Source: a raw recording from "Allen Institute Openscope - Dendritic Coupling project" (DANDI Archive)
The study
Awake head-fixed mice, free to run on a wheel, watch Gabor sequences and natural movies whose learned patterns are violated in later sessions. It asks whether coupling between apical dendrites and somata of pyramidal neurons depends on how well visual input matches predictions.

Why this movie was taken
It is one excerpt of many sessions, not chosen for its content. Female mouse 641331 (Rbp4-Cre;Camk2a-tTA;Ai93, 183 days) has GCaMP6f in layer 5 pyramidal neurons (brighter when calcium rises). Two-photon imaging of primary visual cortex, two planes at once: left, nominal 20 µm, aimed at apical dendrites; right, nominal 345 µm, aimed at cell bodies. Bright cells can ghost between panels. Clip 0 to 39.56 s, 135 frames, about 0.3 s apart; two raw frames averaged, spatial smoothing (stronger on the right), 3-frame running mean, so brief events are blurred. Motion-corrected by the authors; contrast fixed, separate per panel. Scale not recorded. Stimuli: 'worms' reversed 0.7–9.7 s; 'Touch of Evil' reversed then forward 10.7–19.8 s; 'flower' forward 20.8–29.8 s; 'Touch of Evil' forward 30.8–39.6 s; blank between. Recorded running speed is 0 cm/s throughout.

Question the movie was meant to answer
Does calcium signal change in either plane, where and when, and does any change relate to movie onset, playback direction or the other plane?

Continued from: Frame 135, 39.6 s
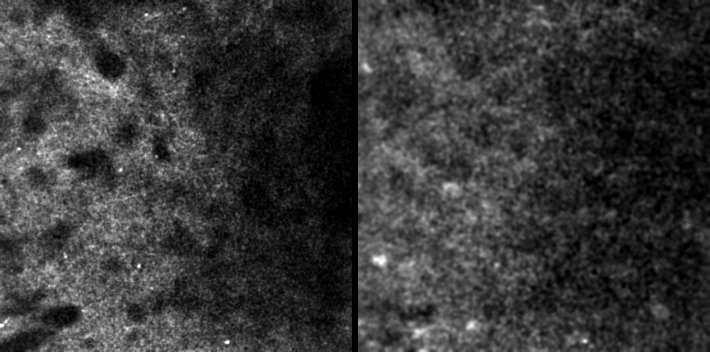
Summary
Layer 5 pyramidal neurons have deep somata and superficial tufts. GCaMP6f reports calcium entering with spikes at the soma, and with dendritic spikes or back-propagating action potentials in the tuft.

Soon after the first clip began, several somata and many tuft branches brightened together, mostly at 1.8–2.1 s, and had largely faded within a few seconds. The second clip evoked no rapid shared response. Single somata rose in turn at 12.4–15 s, and a long forked dendrite and shorter processes lit near 17.1 s. After the flower clip began, somata rose at 21.3–23.6 s, with tuft branches joining at 22.4–23.9 s. Several somata became very bright together near 27 s, in mid-clip, and tuft branches lit at 29.8 s, as that clip ended. The fourth clip brought one strong early soma, a branching tuft event at 33.4–34.0 s, and two intense somata at 36.3 s. These were not the 27 s cells but neurons that had fired at 2.1 and 14.5 s and at 21.8 s. Activity was sparse and brief; calcium usually cleared within seconds. Apart from a small displacement of the deep plane in the first 1.2 s, no clear shift of the tissue was found.

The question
The movie answers partly. Calcium signal clearly changes in both planes: superficially near 1.8, 17.1, 22.4–23.9, 29.8 and 33.4–34.0 s, and in deep somata at 1.8–2.1, 13.9–14.5, 17.4–18.3, 21.5–23.6, 27, 31.6 and 36.3 s. Group activity followed the first and third clip starts, but not clearly the second or fourth, and the mid-clip groups near 27 and 36 s were as strong, so an onset relation is plausible but unproven. In three comparison recordings from this dataset, deep activity was higher soon after a start than later in the clip in only about half of the clips. The first clip ran reversed and the third forward, and both weaker starts were 'Touch of Evil', so movie content may matter more than direction; single presentations cannot show this. Somatic and tuft events sometimes overlapped and sometimes occurred apart. No trunk links them, so coupling remains untested.

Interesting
First, individual neurons re-fired in different company. The upper-edge cell active at 2.1, 14.5 and 36.3 s, the side-edge cell at 21.8 and 36.3 s, another upper cell at 23.6 and 31.6 s, and a fourth at 27 and 37 s each recurred in different clips, at different delays and with changing partners. This fits loosely shared input or spontaneous activity better than a fixed ensemble or one image. I am fairly confident of the identities, but not of the cause. Correlating cells across the session, including blanks, against time-shuffled data would test it.

Second, strong somata often lacked a clear tuft partner, and the tuft at 33.4 s had no proven soma. In other work on V1 layer 5 cells, about 40% of somatic events fade before the distal tuft, whereas almost all tuft events are also seen at the soma (PMC6974354). Unpartnered somata are therefore expected, and an unpartnered tuft most likely belongs to a neuron outside the field. Confidence is moderate; tracing trunks through a z-stack and imaging matched soma–tuft pairs faster would test it.

Third, the diffuse signal rose and fell in both planes together (correlation about 0.8), with its highest level near 13 s, while vessel outlines held and the animal did not run. It could be pooled activity in unresolved processes, perhaps linked to arousal, or an optical change shared by both planes. Confidence in the co-variation is high, in its cause low. Face and pupil video, a calcium-independent marker and a check of signal mixing between planes could separate these.

